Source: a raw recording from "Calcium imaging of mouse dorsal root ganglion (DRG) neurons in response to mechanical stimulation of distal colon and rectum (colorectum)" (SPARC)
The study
The authors keep mouse DRGs connected to the distal colon and rectum ex vivo, stimulate the gut mechanically (distension, mucosal shear) and then chemically, and image which sensory neurons respond and in which ganglia.

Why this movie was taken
It is one of many routine recordings, not chosen for what it shows, and may be uneventful. It shows the L6 ganglion of a female, 25.9 weeks, saline group. VGLUT2 sensory neurons express GCaMP6f (brighter when calcium rises); widefield. The stimulus, read from the file name, is probably graded colorectal distension, 15 to 60 mmHg; onset times are not recorded. Only a small share of the neurons serve the colon. Top: fluorescence as deposited, reduced in size. Bottom: same field, aligned, each spot's rise over its baseline relative to its surroundings (black none, white 6%), lightly smoothed; it hides field-wide changes, and movement, focus shifts or debris can light it up. Rings or crescents there are probably dust. 175 frames, one in 12 of 2100 kept, over about 35 s (timed from this mouse's other recordings); brief events can be missed. Scale not recorded.

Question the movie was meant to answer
Do any neurons in this ganglion change their calcium signal during the stimulus, and if so which and when?

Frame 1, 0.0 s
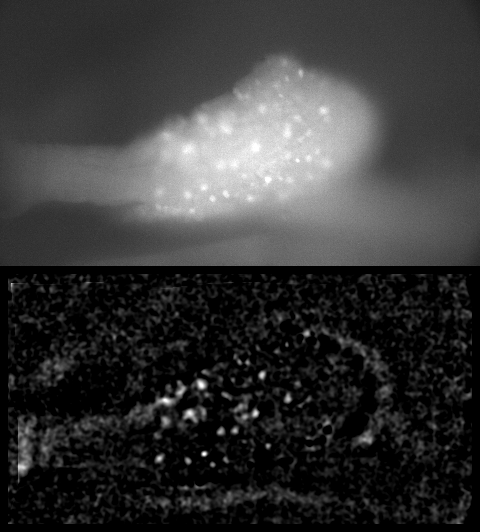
The L6 ganglion houses the cell bodies of sensory neurons, each with one axon that splits to send a branch to the periphery and another to the spinal cord. In mice, L6 and S1 ganglia supply much of the pelvic nerve innervation of the distal colon and rectum. Stretching the gut wall opens mechanically gated channels in the endings. The spikes travel up the axon and can invade the soma, where voltage-gated calcium channels admit calcium and GCaMP6f brightens within a fraction of a second. Graded distension should therefore pick out the few colon-serving neurons and, across pressures, separate low- from high-threshold cells.

Dozens of VGLUT2 somata already stand out here against a diffuse glow from deeper, out-of-focus neurons and fibres, and a nerve or root trunk leaves one end. Their standing brightness need not mean firing, since it also reflects GCaMP amount, resting calcium and depth. Many somata near the trunk sit a few percent above baseline, as do the ganglion's edges and part of the trunk. So many cells at once, with edges included, suggests early bleaching or a shift in tissue position or focus more than colonic drive, though ongoing activity in some cells remains possible. No response can be assigned yet.

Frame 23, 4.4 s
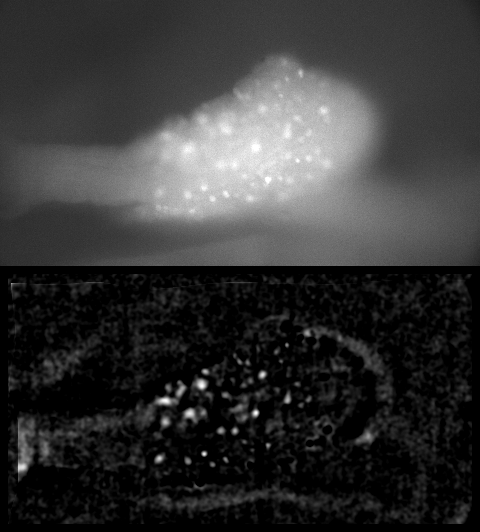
No neuron in the ganglion shows a new calcium response over these 4.4 s. The same somata near the trunk stay a few percent above baseline, with no clear onset or decay, and no previously quiet cell joins them.

That steadiness says something about the cause. After a brief burst, GCaMP6f in a DRG soma usually dims within a second or so, so isolated bursts should rise and fall here. Holding so many cells at a plateau would take sustained, fairly regular firing in all of them. The ganglion's rounded far end keeps its raised outer rim beside a darker inner band just as steadily, the pattern expected if the tissue sits slightly displaced or at a different focus from its baseline position. That probably explains much of the somatic signal too, while fast early bleaching now looks less likely. Either the colon has not yet been distended enough, or its few afferents here are silent, out of focus or too weakly active to detect.

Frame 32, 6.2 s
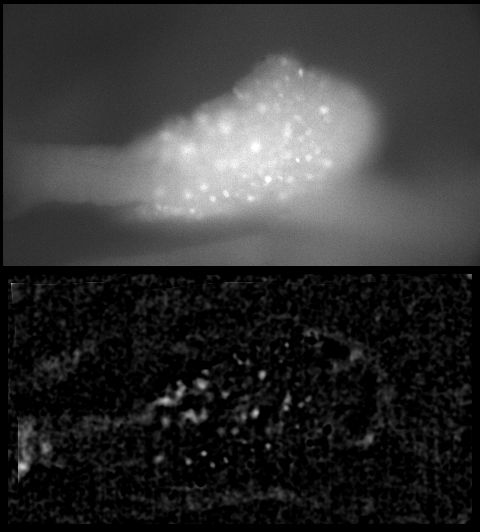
No neuron gives a calcium response that can be separated from movement here. Instead the whole ganglion jumps within about 0.2 s at 4.6 s and then keeps creeping the same way, and the raised somata near the trunk first drop with the jump and then sag. Structures that hold no neuronal cell bodies fade with them, including the ganglion's outer rim at the rounded end and the band of tissue beneath it.

Calcium clearance after firing would dim neurons on their own schedules and leave tissue edges alone, so a shared change of position and depth explains this better. A pull through the attached nerve could supply it. Other recordings of this ganglion under the same stimulus begin with a similar jump at 4.4 to 5.6 s, so this is probably the first distension step tugging on the nerve, although no pressure record confirms it.

The faint patch just inside the rounded rim lies along the shifting edge rather than over a distinct soma. One mid-ganglion point does brighten from about 4.8 to 6.2 s while its neighbours dim. It sits beside an already raised spot, so a soma moving into focus is as likely as a brief low-threshold response.

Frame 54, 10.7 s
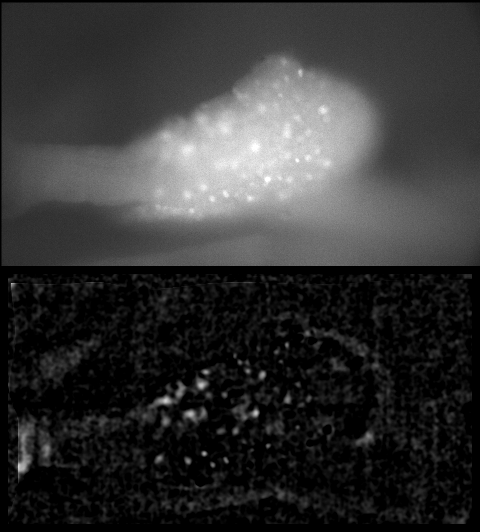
The ganglion now springs part-way back between 9.5 and 9.7 s, about 5.0 s after its first jump. Until then it creeps further, and the trunk-side somata keep sagging to their weakest at about 8.4 to 9.3 s. They regain much of their raised signal together by 9.9 s, along with the rounded end's outer rim, the trunk and the faint tissue outside the ganglion. Irreversible bleaching cannot produce that rebound, and firing would not lift tissue edges.

A hold of 5 s followed by release is what a distension step would impose. Earlier work with colorectum and ganglia in continuity used 5-second steps of 15, 30, 45 and 60 mmHg (PMC6513768). The movement is therefore probably the first and mildest step ending, with the return incomplete because the tissue has been dragged slightly.

One small spot among the somata of the lower-margin cluster brightens by about 2% from roughly 7 to 9.5 s and is back at background by 10.1 s. Its delay after the jump would suit a few spikes near threshold, but a rise this weak cannot be told from the creeping focus. No response to the first step is secure.

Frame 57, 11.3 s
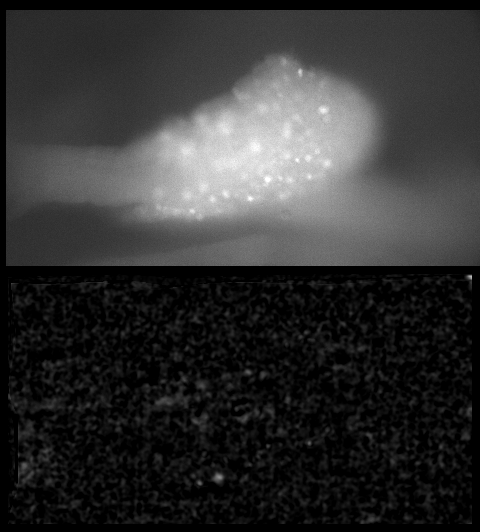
The ganglion is pulled again, farther than before, from about 11.0 s, probably as the second distension step begins some 6.4 s after the first. The raised somata, rim and trunk collapse together between 10.9 and 11.3 s and many trunk-side somata blur, because the tissue moves sideways and in depth through a state close to the display's baseline. That confirms displacement, not firing, as the cause of the earlier plateau.

One spot near the ganglion's lower, trunk-side margin brightens while its neighbours dim. It appears faintly just before 11 s, strengthens through 11.3 s and keeps its place in the tissue, which fixed dust would not do. A rise over about 0.4 s at stimulus onset fits calcium entering the soma of a colonic afferent during a short spike train. But it coincides with the largest movement so far and no sharp soma marks it in the raw fluorescence, so refocusing of a deeper structure is equally plausible. The fainter point beside it lies on a small ring and steps up with the movement, so it is not counted.

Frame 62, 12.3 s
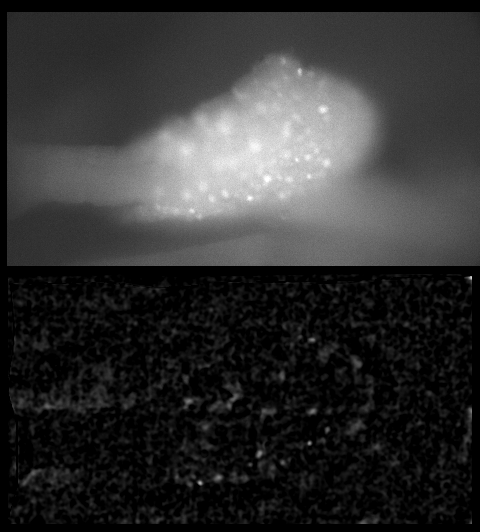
A small neuron in the lower-margin cluster begins to brighten here, gradually, reaching nearly 3% above baseline by 12.3 s. Nothing else in the tissue climbs at this rate: the ganglion completes most of its displacement by about 11.9 s and then holds. A slow climb after the pull is what a soma would show as a stretch-sensitive ending starts to fire and calcium builds up spike by spike, though the rise is still small.

The candidate near the lower, trunk-side margin is strongest at about 11.7 s and has dimmed only slightly by 12.3 s. That is slower than GCaMP6f would normally fade after a single short burst, and no sharp soma marks it. It may be a neuron firing through the step or a deeper structure newly in focus.

The other new signals look mechanical. The trunk's borders, arcs within the ganglion, the inside of the rounded rim and small points on or beside bright somata step up with the displacement and persist without decaying. The point beside the candidate behaves the same way.

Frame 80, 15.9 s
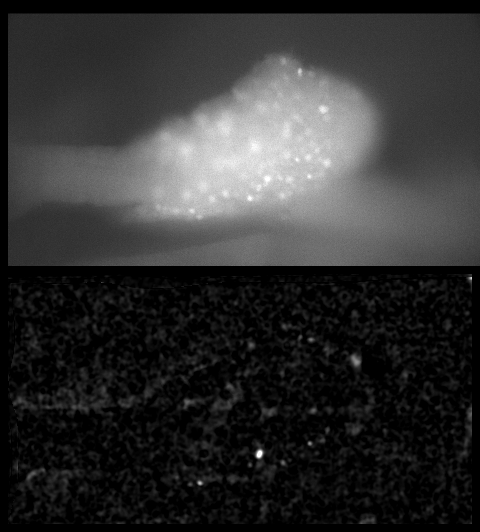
The small neuron in the lower-margin cluster now gives the clearest calcium response so far. Already slightly raised at 12.3 s, it climbs to a plateau by about 14.1 s and stays bright through 15.9 s, and a distinct small soma emerges there in the raw fluorescence, about 8% above its surroundings. Its half-rise comes near 13.5 s, more than 2 s after the ganglion was pulled, while the tissue has been nearly still since about 12 s, so a focus change explains it poorly. The ramp and plateau suggest repeated spiking under maintained colonic stretch, as a slowly adapting afferent would show.

A compact patch in the middle of the ganglion behaves like a second, faster-adapting cell. It rises to nearly 3% by about 13.7 s, then fades almost to background by 15.9 s although the displacement is held throughout. It is blurred, so it may be a deeper soma, but a decay of its own argues against movement.

The earlier candidate near the trunk has sunk to a faint trace, while the point beside it persists without a transient. The patch inside the rounded rim also brightens and holds, but it borders a darkened area and fits displaced tissue better than a neuron.

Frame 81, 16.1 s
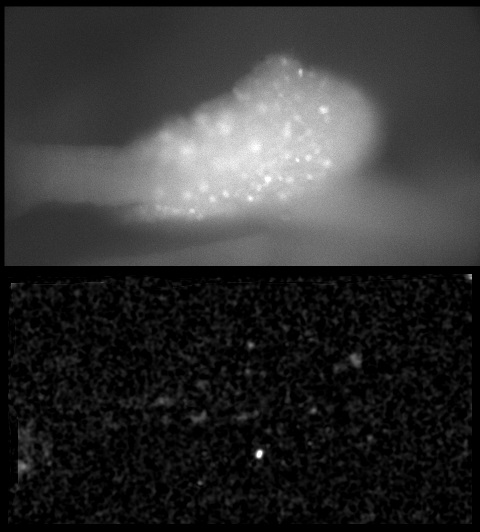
The pull on the ganglion is released, and the small neuron in the lower-margin cluster keeps its calcium raised straight through it. Between 15.9 and 16.1 s the tissue springs about half-way back, 5.0 s after it was pulled, so the second distension step has probably just ended. The raised trunk borders vanish, and two small points drop sharply: the one beside the earlier candidate, and one among the small somata nearer the rounded end, whose raw spot softens too. Falling together within about 0.2 s, along with axon-bundle edges, they follow position or focus.

The active neuron barely changes across the same jump, so its plateau cannot be made by that displacement. If the stretch has only just been relieved, its calcium should linger briefly, because GCaMP6f and the soma's pumps need a fraction of a second or more to register the end of firing.

Faint, diffuse patches appear in the trunk-side half and at the trunk's far end, probably from the same shift. No other neuron switches on.

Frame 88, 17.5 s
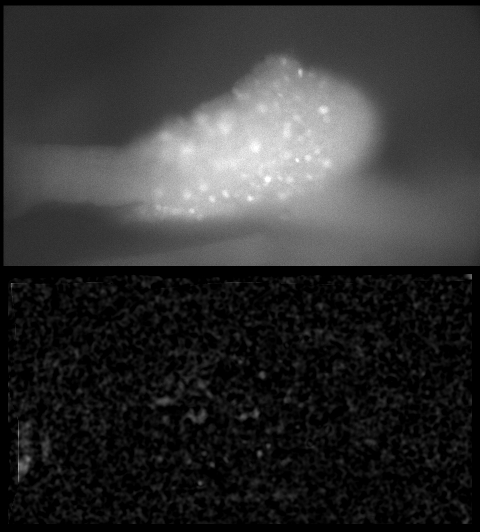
The small neuron in the lower-margin cluster stops responding, and its calcium falls back towards baseline. It still holds at 16.5 s, is down by half at 16.9 s and is only faintly raised at 17.5 s, while its soma sinks into the surrounding glow and adjacent somata stay sharp. The fall starts about 0.4 s after the ganglion was released and takes about a second while the tissue lies still. Movement cannot draw that curve, but the end of firing can, with pumps and buffers clearing calcium once the colon is no longer stretched.

The faint arcs in the trunk-side half strengthen at 16.3 s and hold while this neuron decays, which fits the tissue's new resting position. The patch inside the rounded rim also disappears, without a soma to explain it.

The response stayed above half its height for about 3.5 s, from well after the pull until just after the release. That timing makes relief of a distension step the likeliest reason it stopped, ahead of adaptation or a spontaneous burst. No other neuron convincingly takes over.

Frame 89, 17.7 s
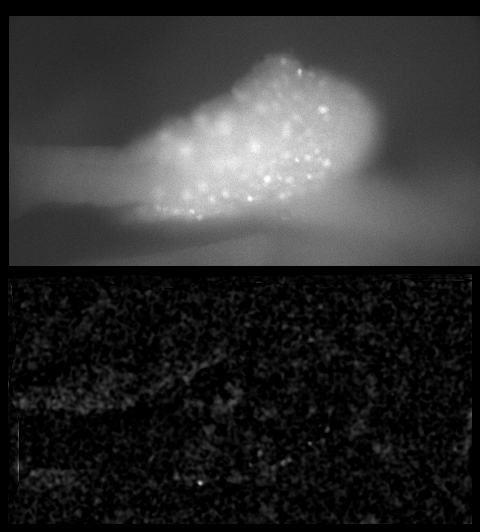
The ganglion is pulled a third time, in about 0.2 s and slightly farther than before, roughly 6.6 s after the second pull; the third distension step has probably begun. Larger trunk-side somata blur, the faint arcs among them largely vanish, and the trunk's borders brighten along with the ganglion's adjoining upper edge. Firing would not raise both borders of an axon bundle and a tissue edge together, so these changes are displacement with some change of depth.

One small spot among the somata on the lower, trunk-side margin brightens sharply in the same step, and a small soma lies there in the raw fluorescence. GCaMP6f can rise this fast after a few spikes, but the exact coincidence with the jump favours refocusing of a small bright cell.

The neuron that responded earlier stays near baseline through the shift. Its signal is therefore not switched on by the change of position itself, and any response to this step has yet to build.

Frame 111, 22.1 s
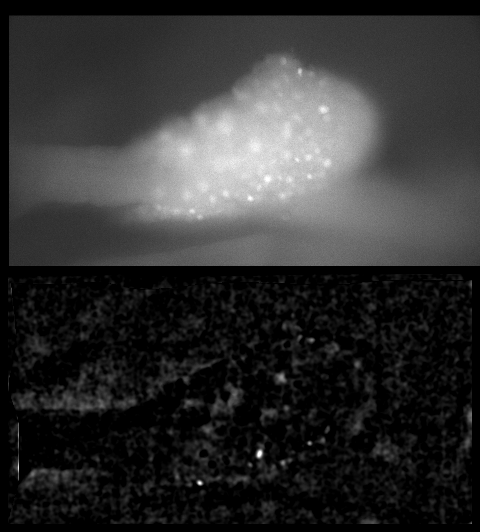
The small neuron in the lower-margin cluster fires again, this time soon after the pull. Its calcium reaches half-height at about 18.3 s, some 0.6 s after the ganglion moved, against more than 2 s in the previous step, and holds through 22.1 s. A shorter delay is what a stretch-sensitive ending would give at a higher pressure. The raw signal peaks near 11% at about 19 to 20 s and eases to about 8% by 22 s although the tissue stays put, so firing probably adapts part-way under the maintained stretch.

The compact patch in the middle of the ganglion rises again too, over roughly 2 s, and holds while the displacement is constant. Arcs, tissue edges and the spot on the trunk-side margin stepped up at once and stayed flat, so the patch's slower climb sets it apart. A recording of this ganglion at another focal depth shows a sharp, strongly responding soma at this place, so the patch is probably a blurred, stretch-responsive neuron.

The spot on the trunk-side margin holds without decay, making refocusing likelier there than firing.

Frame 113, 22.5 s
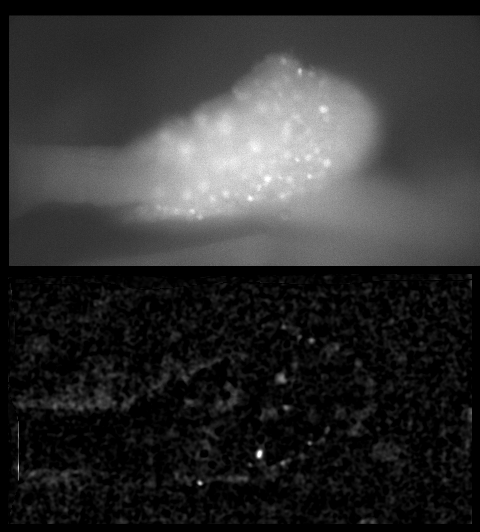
The small neuron in the lower-margin cluster keeps its calcium raised through 22.5 s, and the compact mid-ganglion patch stays raised with it. The ganglion has not moved since about 17.9 s apart from a slight creep, so continued spiking under a maintained stretch remains the best explanation for both. The neuron is no longer falling from its early peak, which suggests that firing has settled to a slower, steady rate, as slowly adapting afferents do.

The trunk borders, the arcs and the spot on the lower, trunk-side margin look weaker at 22.5 s, but the raw fluorescence of the border and the spot does not change. The response display blends neighbouring times, so this dimming reports no change in calcium or position yet.

A compact point near the ganglion's upper edge stands out slightly more, but it was raised from the start of this step along with the other tissue edges. No new neuron can be counted.

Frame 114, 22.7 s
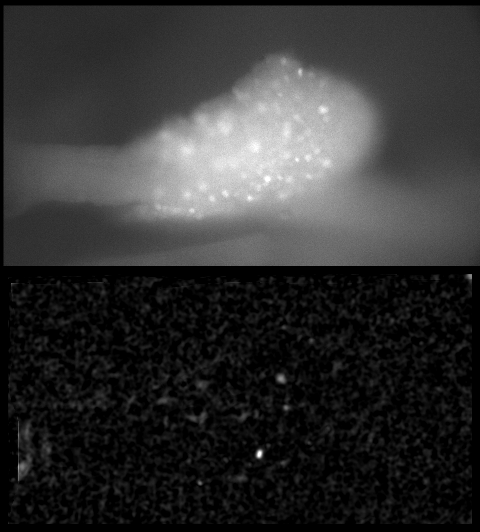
The ganglion is released again, 5.0 s after the third pull, and the small neuron in the lower-margin cluster holds its calcium high across the jump. The third distension step has probably just ended, and the soma has had no time to clear its calcium.

In the same 0.2 s both trunk borders and the adjoining upper edge of the ganglion lose their raised signal. The spot on the lower, trunk-side margin falls to a faint trace, and its raw soma softens. The point near the upper edge fades too. Calcium clearance would hardly stop so many structures together, so refocusing explains both spots better than firing.

The compact patch in the middle of the ganglion, and a fainter point beside it, persist through the shift and keep their place in the tissue. The patch thus behaves like the lower-margin neuron and unlike the edges, which supports a deeper neuron whose calcium outlasts the movement. The fainter point has shown no decay of its own and stays unassigned.

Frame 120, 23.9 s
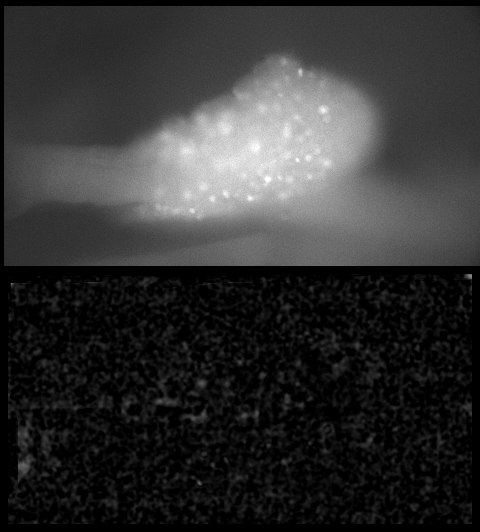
The small neuron in the lower-margin cluster ends its second strong response. Its calcium is falling by 22.9 s, leaves only a trace by 23.5 s and reaches background by 23.9 s, as its soma sinks into the surrounding glow. The tissue lies still meanwhile, so this is calcium clearance after spiking stops or slows sharply, and it begins within about 0.3 s of the ganglion's release, as before. Relief of colonic stretch is the simplest reason for both endings.

The compact patch in the middle of the ganglion fades almost in parallel, holding to about 23.3 s and nearly gone by 23.9 s. The arcs among trunk-side somata instead strengthen at 22.9 s and hold, so movement explains neither decay. A deeper, blurred neuron that shares the stimulus is the likeliest source of the patch.

Both cells thus fired during a held pull and stopped after its release. That pattern supports stretch-sensitive afferents, although the pressure itself is not recorded and another pelvic target pulled by the same movement cannot be excluded.

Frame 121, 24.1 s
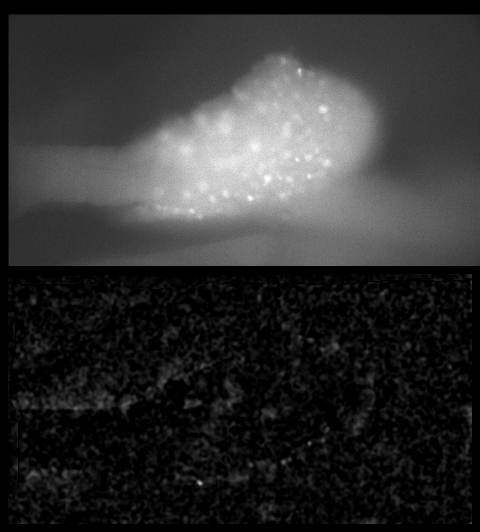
The ganglion is pulled a fourth time, within 0.2 s and 6.4 s after the third pull, so a further distension step has probably begun. The trunk's borders and the adjoining upper edge brighten, a band appears inside the rounded rim, and larger trunk-side somata blur. The lower, trunk-side spot returns sharply with them, as it did at 17.7 s, so refocusing of a small soma is much likelier than firing. Faint points along the lower margin rise in the same step and cannot be counted as new activity.

No neuron shows a separable response yet. The lower-margin neuron and the mid-ganglion patch are at background at the moment of the jump, although the tissue already sits almost where it did when both were bright. Position alone therefore does not light them.

Pulls of equal length at a nearly fixed interval suit a computer-timed pressure series better than gut contractions or perfusion drift. If so, the lower-margin neuron should fire again within a second, as it did in the previous step.

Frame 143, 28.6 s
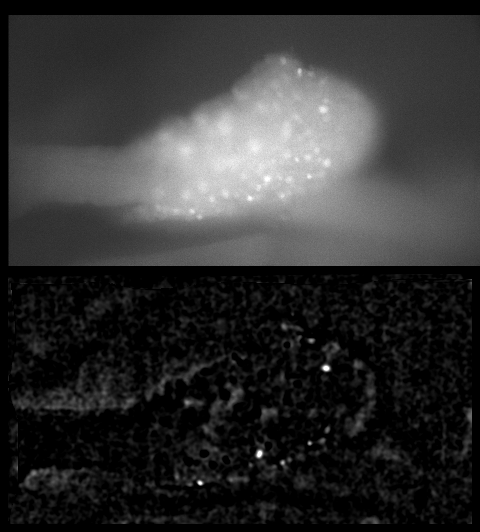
The small neuron in the lower-margin cluster fires for a third step in a row, reaching half-height at about 24.7 s, some 0.6 s after the pull, and still high at 28.6 s. The tissue is held nearly still throughout, so spiking under sustained stretch explains the plateau better than focus.

A second neuron joins it. Toward the rounded end, just beside an already bright soma, a compact spot begins to rise at 24.9 s, is strong by 25.5 s and gains about 6% against its surroundings. It dips near 27.7 s and recovers, an irregularity that fits a fluctuating spike rate and nothing mechanical. It had been silent through the previous pulls, so a higher threshold is plausible if pressure rises from step to step.

The mid-ganglion patch returns by 24.9 s, holds to about 27 s, then fades to a faint trace by 28.6 s while the other two persist. Decay during a held pull points to a faster-adapting neuron out of focus. A weaker spot between this patch and the rounded end strengthens to about 27 s and then fades, and remains only tentative.

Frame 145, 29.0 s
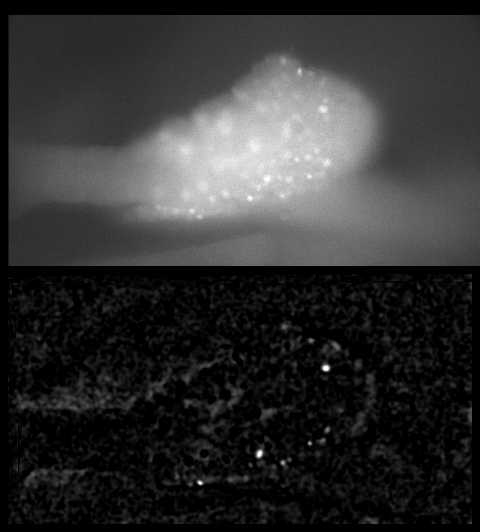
No neuron switches on or off here. The small neuron in the lower-margin cluster and the second neuron toward the rounded end both keep their calcium high through 29.0 s, so each is probably still spiking, nearly 5 s into the pull. Plateaus that outlast the step's first seconds mark both as slowly adapting, unlike the mid-ganglion patch, which has already faded almost to background.

The tissue is still held. The trunk borders, the ganglion's upper edge and the arcs look weaker at 29.0 s in the response display, but the raw fluorescence of the border and of the lower, trunk-side spot has not changed, because the display blends neighbouring times.

The two earlier strong responses outlasted the ganglion's release by a few tenths of a second and then decayed. If the pull marks a distension step of about 5 s, the release is due almost at once, and both neurons should then fall together. Their fall would support a shared stretch stimulus.

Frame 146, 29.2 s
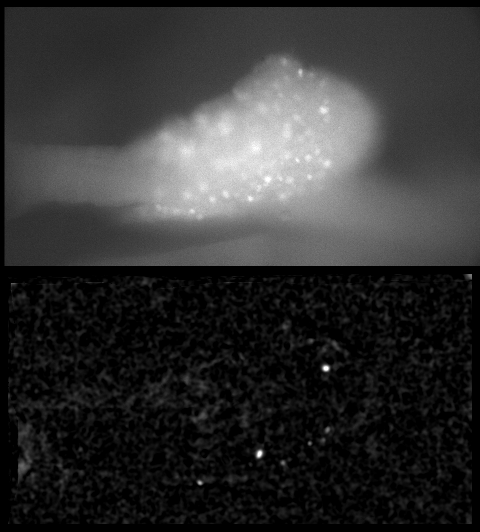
The ganglion is released from its fourth pull after 5.0 s, and both active neurons keep their calcium high across the jump. The lower-margin neuron and the second neuron toward the rounded end barely change, although the trunk's borders, the ganglion's upper edge, most of the rim and the thin line along the lower, trunk-side margin collapse within about 0.2 s. This is the second neuron's first test against a large displacement, and its persistence strengthens the case that it is spiking.

The refocusing soma on the trunk-side margin dims, as do small points near the rounded end, so these still follow position. A diffuse patch at the trunk's far end appears in the same step, much as at 16.1 s, and has no cell bodies to explain it.

The lower-margin neuron has now outlasted a third release. The lag is what calcium predicts, since stretch and tissue position change at once but the soma clears its calcium over the following second. The fall itself has not yet appeared.

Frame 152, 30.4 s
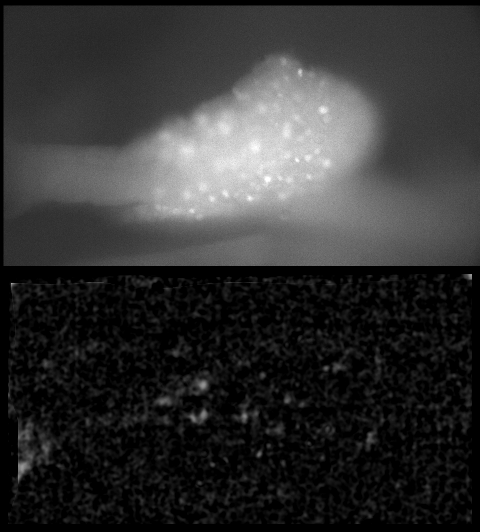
Both active neurons now lose their raised calcium over about a second, as expected if spiking stops or slows sharply and pumps and buffers clear the cytosol. The cell toward the rounded end is weaker by 29.4 s, and the lower-margin neuron follows by about 29.6 s. Only traces remain at 30.4 s, and the lower-margin soma has sunk into the surrounding glow. The tissue has lain still since its release at 29.2 s, so the gradual decay is not a focus jump.

Two cells in different parts of the ganglion fall together within half a second of the release. A shared stretch stimulus explains that best, with the second neuron recruited only in this last step, as a higher-threshold afferent would be. Independent bursting would hardly end both at this moment.

Arcs around large trunk-side somata rise by 29.4 s and then hold, marking the tissue's resting position. The spot on the lower, trunk-side margin drops mainly with the release and fades slowly afterwards, so it still looks position-dependent. Without a pressure trace the link to the colon remains an inference, now a strong one.

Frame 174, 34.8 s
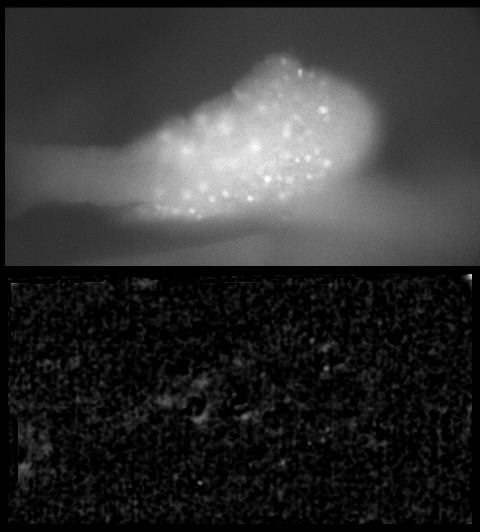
The neuron in the lower-margin cluster stays quiet, and the ganglion is not pulled again. At the earlier interval another pull was due near 30.5 s, but the tissue only creeps slightly, the trunk's borders do not brighten, and the arcs around trunk-side somata fade slowly. Four pulls fit a four-step pressure series that is now complete, as in the earlier protocol of 15, 30, 45 and 60 mmHg (PMC6513768). The neuron's silence is therefore what a stretch-driven afferent should show once the stimulus has ended.

The second neuron, toward the rounded end, does not stay silent. It gives three separate small rises at the same place, peaking near 31.6, 33.2 and 34.4 s, the middle one strongest, each fading within about a second while the tissue stays almost still. Short, irregular spike trains would produce this, either as after-discharge following the strongest step or as spontaneous firing. A weaker spot between the ganglion's middle and the rounded end also rises briefly around 33 s, so residual colonic movement could have excited both.

A point on the lower, trunk-side margin holds without decay and remains unassigned.

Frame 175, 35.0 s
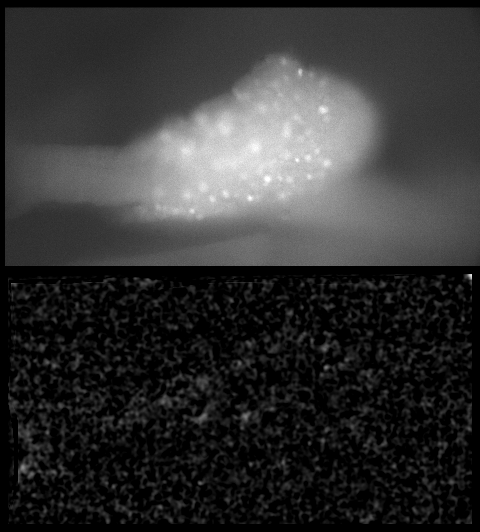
No neuron switches on in the last 0.2 s. The lower-margin neuron stays at background, so its calcium has remained low ever since the fourth pull ended. The second neuron, toward the rounded end, is still faintly raised and fading from its latest small rise at about 34.4 s, so it has not fully returned to rest.

The point on the lower, trunk-side margin drops to about the level of the grain, while the arcs beside large trunk-side somata weaken but persist. The grain is stronger across the whole field, including outside the ganglion, so a noisier final image could hide a signal this weak. The point's fade therefore cannot be read as calcium clearance.

The recording ends with the ganglion in its released position. One neuron has fallen silent with the end of the pulls, while the other keeps some irregular activity after them.

